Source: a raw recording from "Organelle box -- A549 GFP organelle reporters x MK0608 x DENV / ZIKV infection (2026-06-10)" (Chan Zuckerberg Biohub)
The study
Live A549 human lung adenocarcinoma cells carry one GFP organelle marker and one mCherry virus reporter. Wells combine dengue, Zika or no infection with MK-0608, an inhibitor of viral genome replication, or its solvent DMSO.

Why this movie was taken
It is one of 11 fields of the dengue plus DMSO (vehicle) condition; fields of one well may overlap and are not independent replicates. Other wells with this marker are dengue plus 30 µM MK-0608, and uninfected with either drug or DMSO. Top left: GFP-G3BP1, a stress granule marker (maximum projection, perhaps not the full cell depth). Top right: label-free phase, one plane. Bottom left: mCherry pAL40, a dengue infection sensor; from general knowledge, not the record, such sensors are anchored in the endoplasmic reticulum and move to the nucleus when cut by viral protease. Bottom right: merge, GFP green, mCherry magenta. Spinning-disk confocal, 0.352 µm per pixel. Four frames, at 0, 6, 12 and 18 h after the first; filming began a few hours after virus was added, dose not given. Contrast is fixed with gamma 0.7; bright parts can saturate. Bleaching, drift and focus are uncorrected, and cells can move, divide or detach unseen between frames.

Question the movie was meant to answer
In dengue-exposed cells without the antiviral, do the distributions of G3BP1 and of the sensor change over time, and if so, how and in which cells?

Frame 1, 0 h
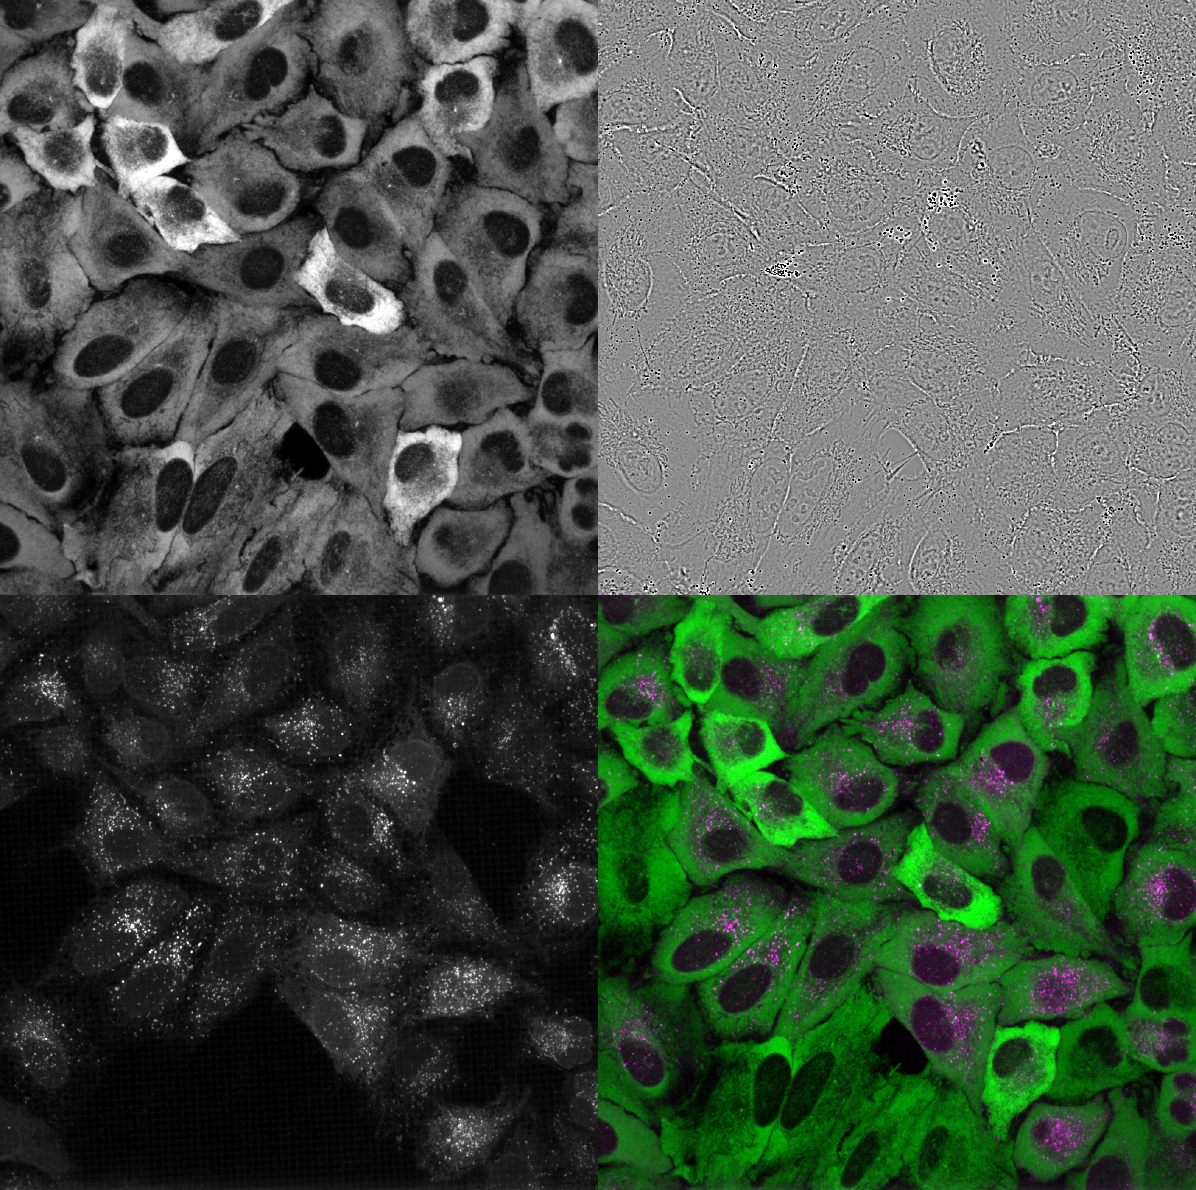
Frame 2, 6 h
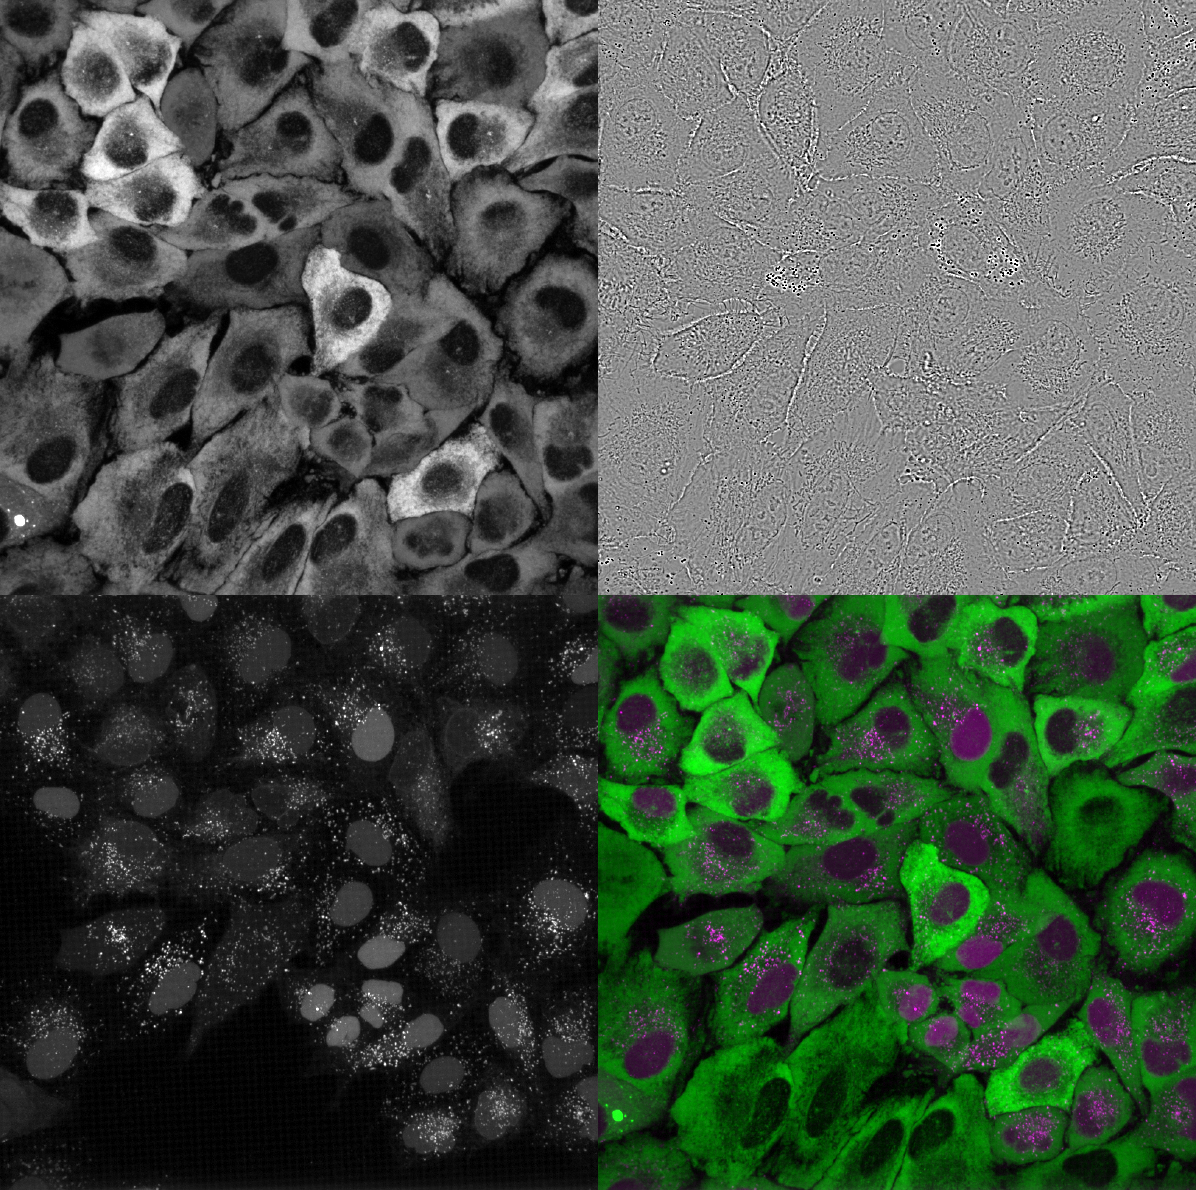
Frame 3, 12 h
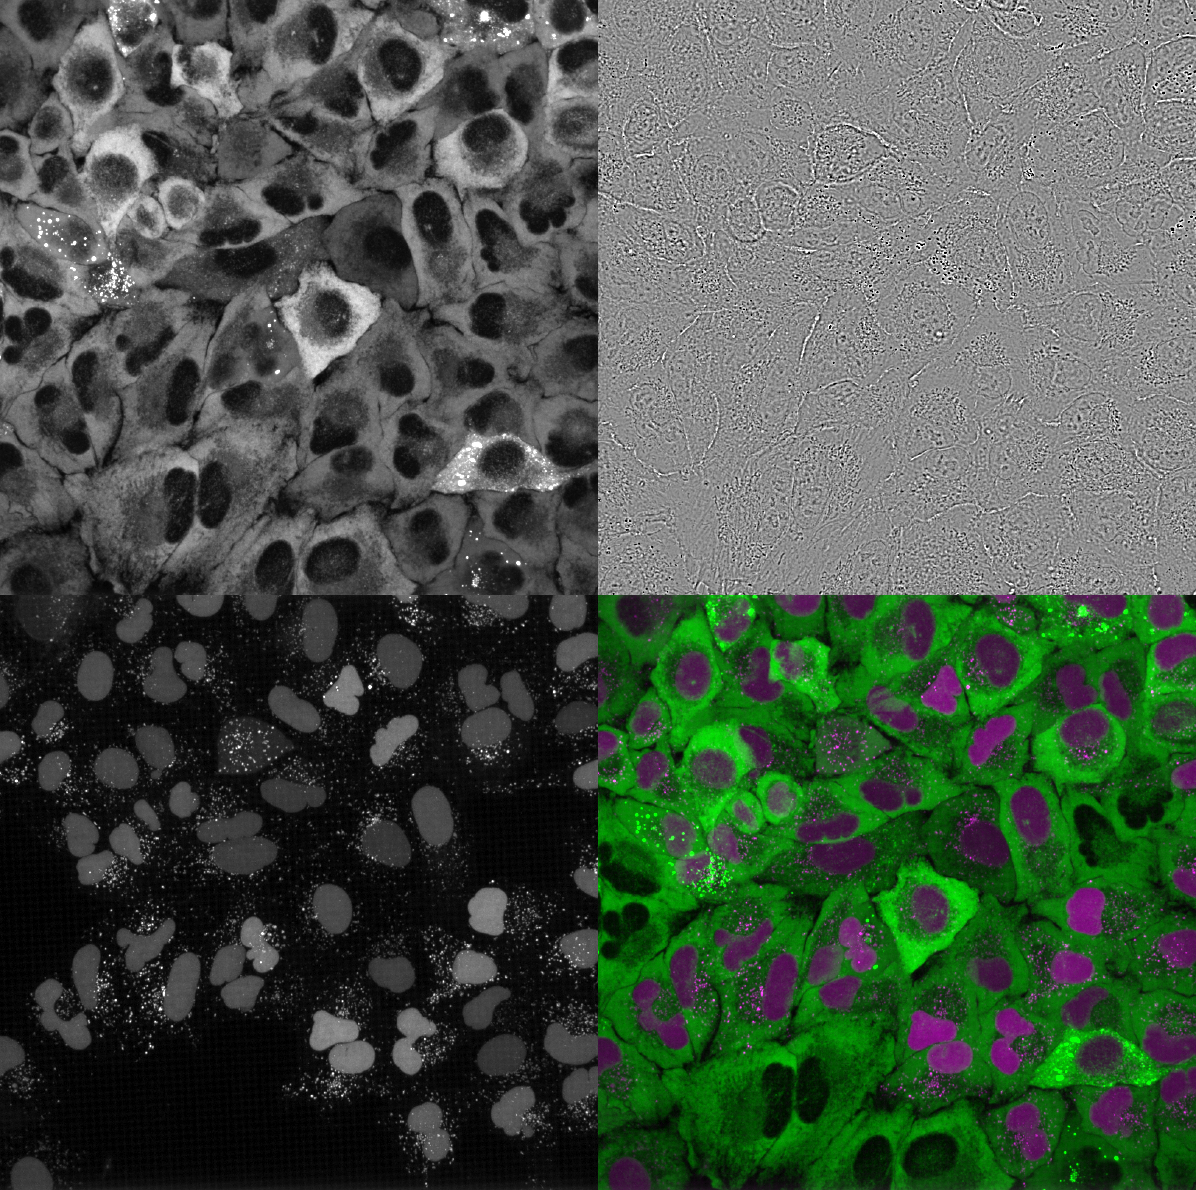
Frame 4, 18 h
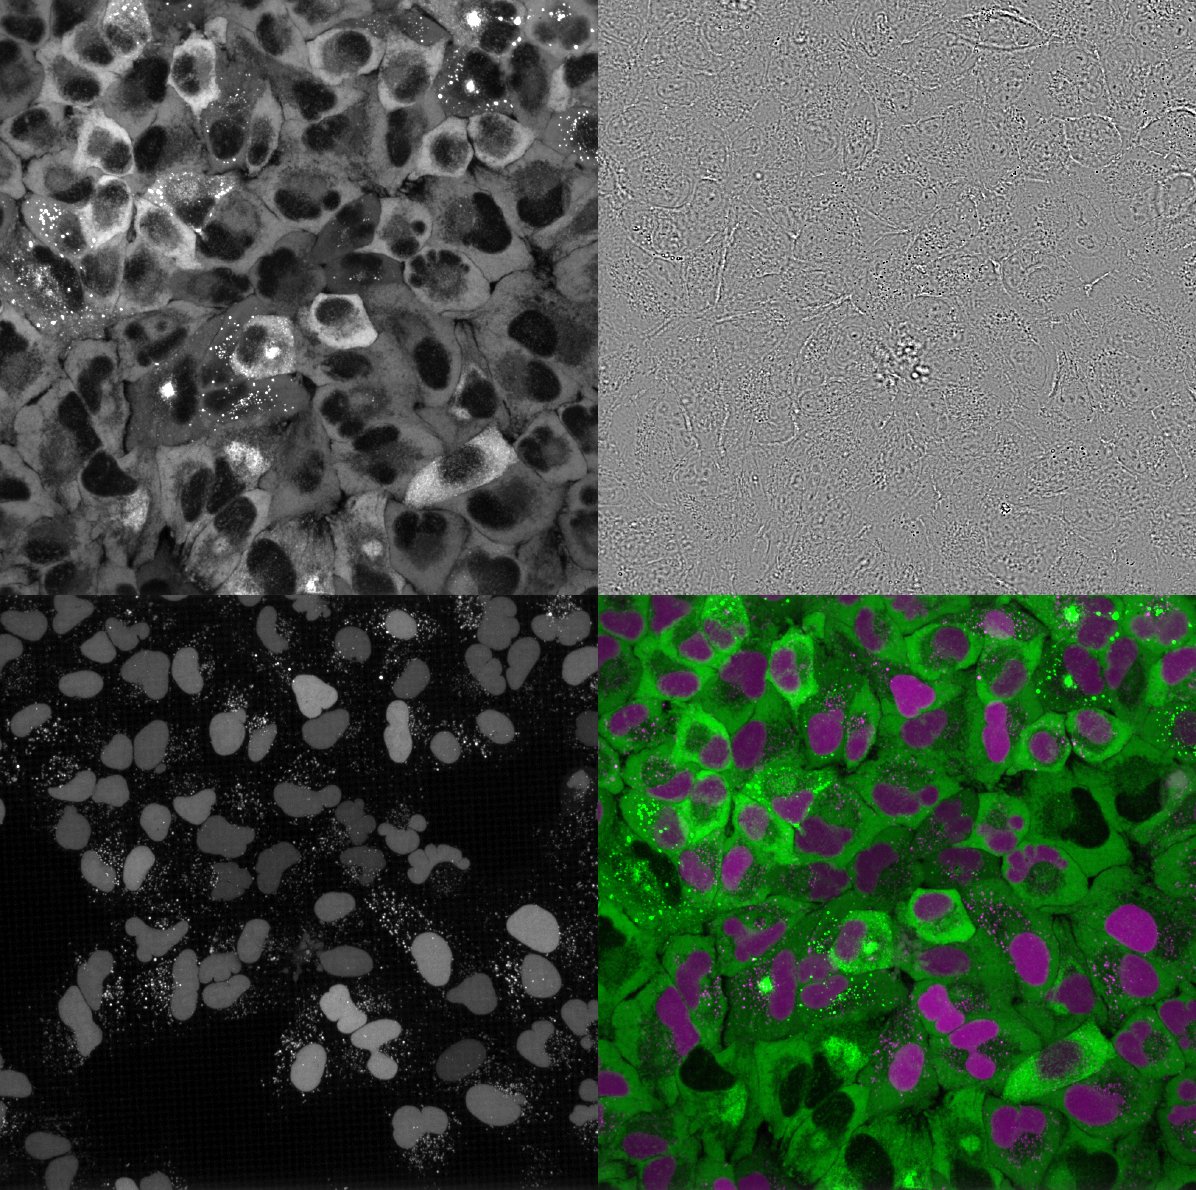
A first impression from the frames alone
Possible sister cells with opposite G3BP1 outcomes. One very bright G3BP1 cell can be followed by brightness and position at 0, 6 and 12 h, diffuse each time. At 18 h two bright cells lie there: one has a large compact body beside its nucleus, the other stays diffuse. If they are daughters of the one cell, they shared infection history and roughly shared G3BP1 level, so condensation would be set by something acting after division, such as unequal inheritance of replication membranes, PKR activity or local signals. The division itself was not seen; the lineage is inferred.

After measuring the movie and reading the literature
Likely sister cells differ in stress granules
In a dengue-infected culture, one bright cell was probably replaced by two smaller cells, one with clumped G3BP1 and one without, but this is one event at one time point and cannot show that division set different fates.

The decisive test, granule agreement in verified sisters against unrelated cells over time, cannot be run on four frames. What follows concerns one event.

Seen: a very G3BP1-bright cell lies near the centre at 0, 6 and 12 h without a large condensed body, and at 18 h two bright cells are there. The left has a saturated body about 3.8 µm across and small puncta; the right is smooth. An edge-tolerant blob count gives 0 at 12 h, then 5 left and 0 right. Two earlier detectors, which respond to bright edges, did not separate the two cells.

Inferred: division, about 75%. Each 18 h cell holds 35-47% of the earlier projected GFP, and one nucleus of 1646 px is replaced by nuclei of 1091 and 978. Against this, 20% of the GFP is unaccounted for, total nuclear area and sensor rose, and the matching sensor levels are common in the field. A dim granular neighbour stood at the left cell's position at 12 h and its lobed nucleus is missing at 18 h. To be the left cell, its GFP would have had to double and its nuclear sensor fall by 30%.

Untested: why they differ. Timing alone may suffice. One bright cell in the same field appears diffuse at 6 h, granular at 12 h and largely cleared at 18 h, although other cells look granular in both late frames. And 14 of 78 nuclei are granular, so unrelated cells would disagree 29% of the time. Neighbours disagree as often as chance here and less often in three other fields, so that baseline is only a guide.

Elsewhere in the same well, two bright cells become four, and two of these are punctate at 18 h. Depending on which are sisters, 2 of 2 or 0 of 2 pairs disagree. Another field has a possible agreeing pair. None is an independent replicate.

The maximum projection could place a neighbour's granules over the left cell or miss granules in the right one; gamma coding and saturation make the GFP sums approximate. Fixed contrast makes a pure display effect unlikely.

No paper comes with the record. The nearest opened paper, a review, describes transient granules in HCV-infected cells, warns about snapshots, and notes that it is unclear how granule-forming infected cells differ. Roth and colleagues cite sporadic oscillation in dengue-infected Huh7 cells. I found no sister comparison in limited searching; that is all that would be new. A lasting difference set after division stays possible, at about 12%. Dense lineage imaging would decide it.

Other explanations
1. A lasting sister difference set at or after division (replication membranes, PKR, local signals): about 12%. For: discordance at similar sensor level; a possible second case in C_3_6. Against: not separable from timing; a possible agreeing pair in C_3_11; no dsRNA or PKR readout; the sensor shows no difference but does not report replication membranes.
2. Not sisters: the left cell is the dim granular neighbour at (258,350) at 12 h, contracted, while the bright cell shrank: about 20%. For: same position, already granular, its lobed nucleus missing at 18 h, debris between the pair. Against: nuclear sensor would fall from 0.257 to 0.179 while those of neighbours matched by position rose about 5-20%; nuclear area would fall from 1581 to 1091; cytoplasmic GFP would double from about 0.2-0.25 to 0.5; and the bright cell would lose about 60% of its signal.
3. Projection: body or puncta belong to an overlapping or engulfed neighbour: about 10%. Granular dim cells adjoin it; z planes are not available. A projection not spanning the cell could equally miss granules in the right cell.
4. Perinuclear aggregate rather than stress granule: open; one marker cannot tell. Inheriting a ready-made body is unlikely, as none was visible at 12 h.
5. Pure display artefact: unlikely; contrast is fixed and the adjacent bright cell is smooth. Saturation does limit size and brightness of the body.

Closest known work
Nearest opened: PMC12472450 (review). It reports that Ruggieri 2012 saw transient granule formation and dissolution in HCV-infected, interferon-treated Huh-7 cells by live imaging, about 97% of cells having them at least once, and that snapshots may underestimate the response. It says a low percentage of ZIKV-infected cells form granules, in agreement with a 2015 DENV study, and that how these cells differ is not clear. Same: reversible, heterogeneous granules in infection. Left as new: only the comparison of probable sisters, in 1 event.
- PMC5225315 (opened): DENV in Huh7, no granules detected; cites earlier "few sporadically oscillating SGs" in DENV-infected Huh7. Different line; no lineage in the passages read.
- PMC13497286 (opened): live G3BP1 imaging in MHV and SFV infection; granules form and dissolve; other viruses, no lineage passage returned.
- PMC3873964 (Ruggieri 2012): tried, not in the open collection.
- Xia 2015 (DENV and G3BP1 granules in human lung epithelial cells): title only, from the review's references.
- PMC1750924 (not opened; listed in a check, which also gave the related abstract PMC1750924's companion PMC research article on aggresome inheritance): aggregates pass to one daughter; here no body was seen before division.
- PMC6418128 (not opened, abstract): sister cells correlate in transcription; no virus.

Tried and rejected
- Local-median residual detector: also flagged the smooth right cell (154 v 200 px); its near-and-matched pair result (0 of 18 discordant) goes against sister-like discordance but is unreliable and includes lobes of single nuclei.
- White top-hat detector: called most cells granular, scored the right cell above the left (492 v 453), and fired in control fields.
- Hessian detector: finds visible granules and stays low late in the two control fields; it was chosen after the first two failed, so the separation is not a blind test. Tuned to small puncta, it under-counts the large body.
- Nearest neighbours as a stand-in for sisters: too crude, partly lobes of one nucleus.
- Phase panel: debris but no midbody identified.

